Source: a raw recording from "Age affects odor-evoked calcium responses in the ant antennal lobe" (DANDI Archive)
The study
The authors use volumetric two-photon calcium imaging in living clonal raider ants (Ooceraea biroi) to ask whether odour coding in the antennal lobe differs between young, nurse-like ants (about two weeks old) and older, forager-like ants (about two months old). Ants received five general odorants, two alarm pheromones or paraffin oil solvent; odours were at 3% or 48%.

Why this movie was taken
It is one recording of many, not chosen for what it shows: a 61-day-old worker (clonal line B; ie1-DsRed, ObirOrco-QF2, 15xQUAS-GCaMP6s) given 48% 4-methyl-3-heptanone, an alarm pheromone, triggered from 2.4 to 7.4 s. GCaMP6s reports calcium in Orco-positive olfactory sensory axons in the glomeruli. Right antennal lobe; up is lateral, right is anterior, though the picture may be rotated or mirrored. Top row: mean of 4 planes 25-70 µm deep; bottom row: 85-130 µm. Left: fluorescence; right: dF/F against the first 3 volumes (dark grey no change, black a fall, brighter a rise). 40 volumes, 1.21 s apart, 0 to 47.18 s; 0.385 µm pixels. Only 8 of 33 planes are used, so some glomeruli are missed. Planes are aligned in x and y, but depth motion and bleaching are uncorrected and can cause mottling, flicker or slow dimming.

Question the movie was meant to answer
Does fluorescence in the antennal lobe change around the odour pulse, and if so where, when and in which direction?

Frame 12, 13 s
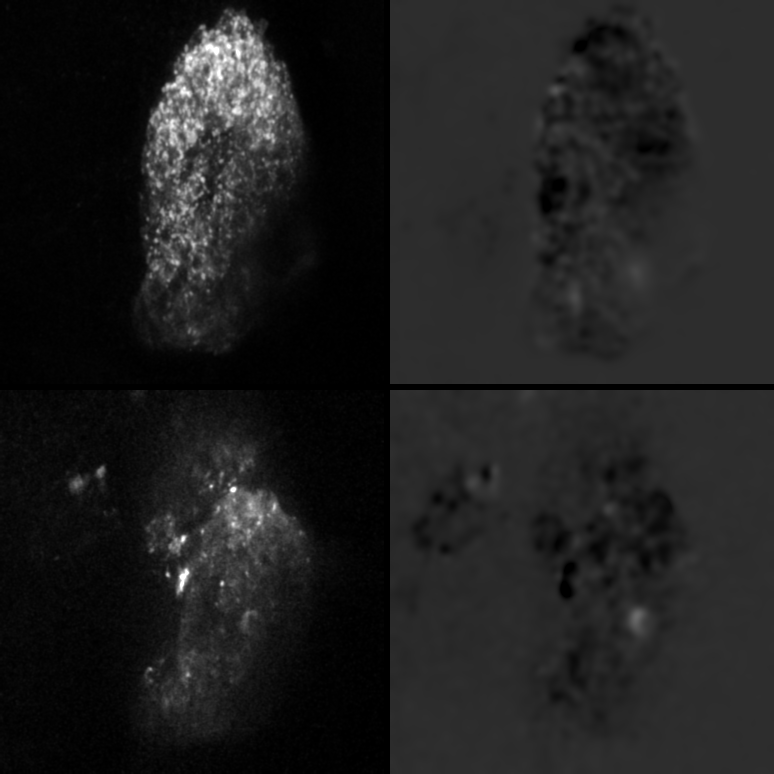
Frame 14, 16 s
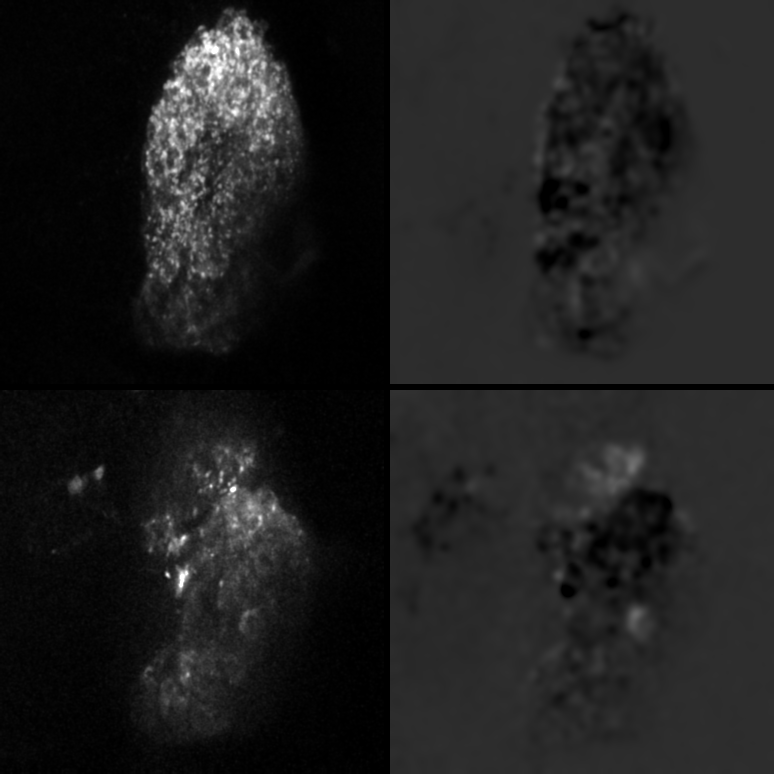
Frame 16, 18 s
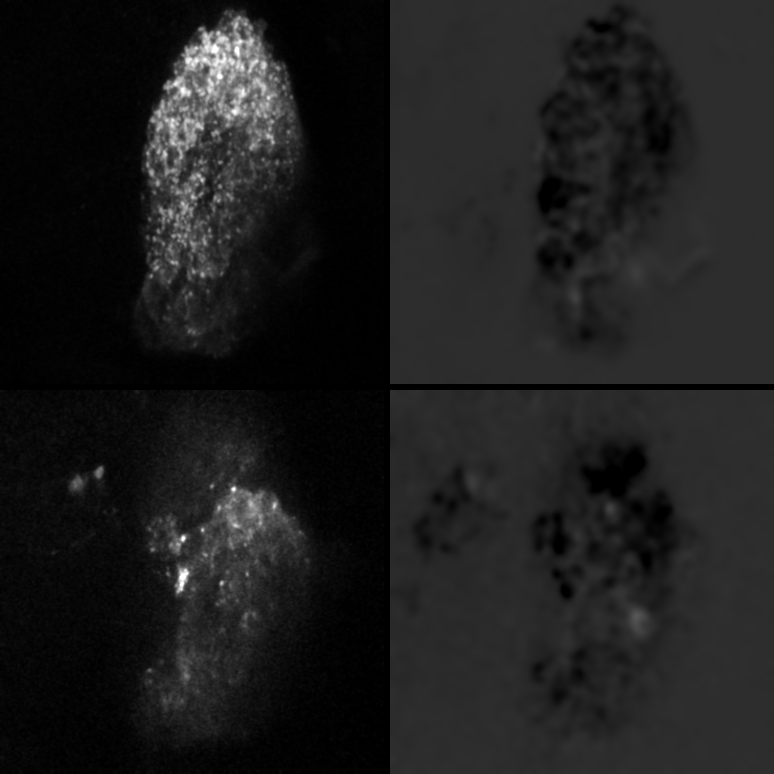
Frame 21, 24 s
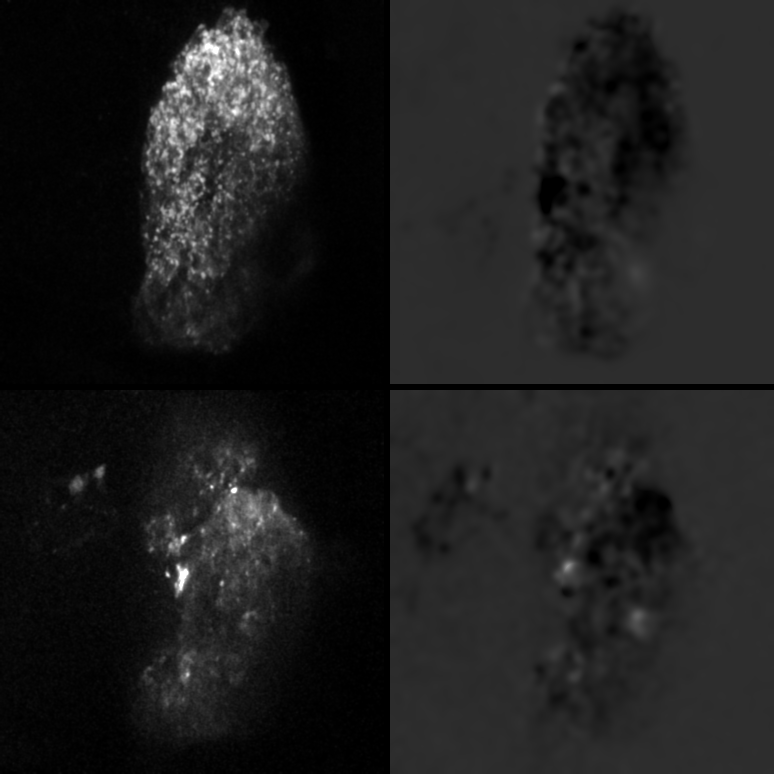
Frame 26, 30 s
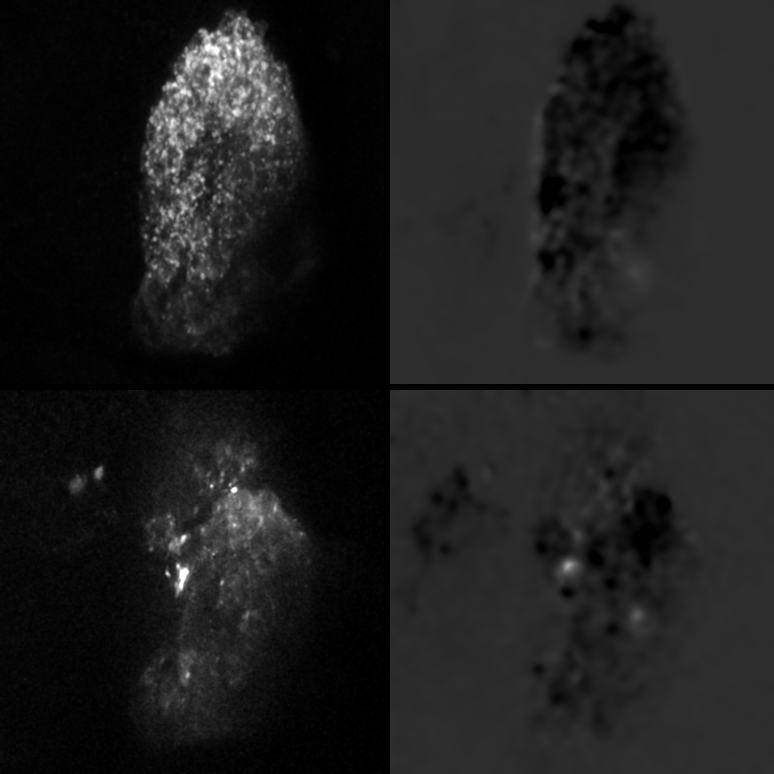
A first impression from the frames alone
One compact deep glomerulus holds raised axonal calcium for about 25-30 s after a 5 s pheromone trigger. Frames: the patch rises from about 8 s, is clear by 10 s, is strong at 13 s, holds a plateau to about 27 s, is faint at 34-36 s and gone by 47 s. It stays in one place while the lateral terminals flip sign. Established knowledge: GCaMP6s usually decays within seconds, so the indicator alone does not explain the plateau. Inference: lingering odour, receptor neurons that keep firing, or slow calcium clearance in the terminals could hold it up. A persistent alarm-pheromone input could keep an alarm state going after the odour is gone. The earlier notes report a weaker rise at the same site in a repeat trial.

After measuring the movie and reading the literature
Slow, lingering pheromone response in an ant glomerulus
In an ant given a 5-second puff of alarm pheromone, one small spot in the brain's smell centre lit up and stayed lit for nearly half a minute; three other pheromone recordings also showed slow responses, but so did one ordinary odour, and because nobody measured how long the smell lingered this is not evidence of a special alarm signal.

What could not be tested comes first: how long the odour stayed at the antenna, and whether solvent alone acts. No conclusion about persistence after odour loss is therefore shown.

The response itself is real. In an old ant given alarm pheromone, the arch-shaped rim of one deep glomerulus brightens and later dims in place. It starts at 8.5 s, reaches 0.40 by 9.7 s and stays above half maximum 23 s uncorrected, or 27-29 s corrected for surroundings, movement or estimated bleaching. None of 352 other discs equals it. Because the site was chosen for its brightness, the fairer test is the repeat trial at that pre-chosen place: 2 of 314 discs exceed it. The repeat is weak and movement-contaminated, above half maximum for 8.5 s uncorrected and 21 s corrected. Plane averaging hides true depth and extent. A shallow site rises with the deep one, so 'one glomerulus' is unproven.

It is odour-selective in the one comparison available: isopropanol, which activates other deep glomeruli in this ant, gives nothing at either site.

Persistence is the doubtful part. In 4 of 4 pheromone movies from 3 ants the corrected response lasts 21 to over 40 s. One 3-hexanone movie, at 3%, lasts 18 s, so outlasting the pulse is not confined to pheromone. Against a uniform slowness, two isopropanol sites in the main ant were shorter than the patch without correction (14.5 and 10.9 s), although longer than the uncorrected repeat, and the corrections disagree about one of them. The indicator alone therefore does not dictate the length.

Onsets vary from 3.6 to 8.5 s, and here the rise follows the nominal 7.4 s offset. I infer that trigger times do not give exposure. Slow odour arrival and loss, with slow calcium decay, is my preferred account at 70%. Adsorption to surfaces is a recognised cause of such shapes, though the pheromone is described as quite volatile. Continued firing, about 19%, remains open. Fly receptor axons can show prolonged calcium after sharp pulses, although most fly glomeruli return rapidly, and ant output neurons can return slowly.

The authors evidently expected slow signals: their peak window is about 10-16 s and they integrate from frame 6 to the end. Captions indicate that pheromone time courses are plotted. The text notes a slower decline in older ants for 3-hexanone in one pheromone glomerulus. I did not see the figures, could not open the earlier Cell paper, and cannot name this glomerulus. What is left as new is a duration for one site. A photoionisation trace at the antenna, a solvent trial and matched odours in the same glomerulus would decide. Any role in sustaining alarm is untested.

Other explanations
1. Receptor neurons keep firing after the odour has gone: about 19%. For: flat plateau; longer than the 3-hexanone response, and than the isopropanol sites in some but not all analyses. Against: different glomeruli, ants and concentrations; 3-hexanone also outlasts its pulse.
2. Off-response, because onset follows nominal offset: about 4%. For: 8.5 s versus 7.4 s. Against: isopropanol in the same ant also starts late (6.0 s); ant 2 starts at 4.8 s.
3. Depth drift or bleaching artefact: about 4%. For: a slow drift cannot be fully excluded in plane averages; the repeat flickers with movement (r = 0.78). Against: 0 of 352 discs match, removing movement leaves 28 s, lobe dimming has the opposite sign, the same site rises in the repeat.
4. Valve, air-pressure or solvent response: about 3%. For: no paraffin-oil trial. Against: none with isopropanol at either the deep or the shallow site.

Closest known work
Nearest: PMC11265976 (opened; Hart 2024, the source): same ants, indicator, odour and sparse compact responses; captions indicate full time courses; slow decline named only for 3-hexanone in PGb. Left as new: at most the measured duration, about 27-29 s corrected, for one glomerulus.
PMC5960692 (opened in passages; Drosophila): odour-specific post-stimulus calcium with a 'prolonged' class in receptor-neuron axons, odour pulses checked by photoionisation detector; most glomeruli fell rapidly after offset. Differs: fly, GCaMP1.3, 10 s stimuli, general odorants.
PMC2841603 (opened in passages; Camponotus fellah): ant projection neurons, 1 s general odours; slow return over several seconds, some prolonged responses, some maxima after offset. Differs: output neurons, much shorter tails.
PMC12758820 (opened in passages; odour delivery): slow rise and decay are usually attributed to surface adsorption, strong for low-volatility compounds; part is the detector itself. Differs: no ant; a find for heptanone returned no passage.
PMC3499765 (opened in passages): fly receptor-neuron dynamics depend on receptor type.
PMC9941220 (opened in passages): clonal raider ant alarm behaviour; 4-methyl-3-heptanone is 'still quite volatile', which weakens a pure low-volatility account.
PMC10334690 (Hart 2023, Cell): tried, not in the collection.

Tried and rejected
Bleaching or global change: rejected, opposite sign. Fast movement: rejected for the main deep and shallow sites, present in the repeat. Saturation: none at the patch. A site that responds to any odour: rejected against isopropanol after registering trials (shifts 4-5 px). My own first claim that slowness is general: narrowed, because isopropanol sites are shorter in several analyses. Pheromone-only persistence: not supported, because 3-hexanone is also slow. The isopropanol site at (117,223) has a late second hump, so its duration depends on the correction used. The shallow site in the repeat is weak (17 of 411 discs exceed it). Calcium clearance could not be separated from an odour tail. Searches found no closer match.

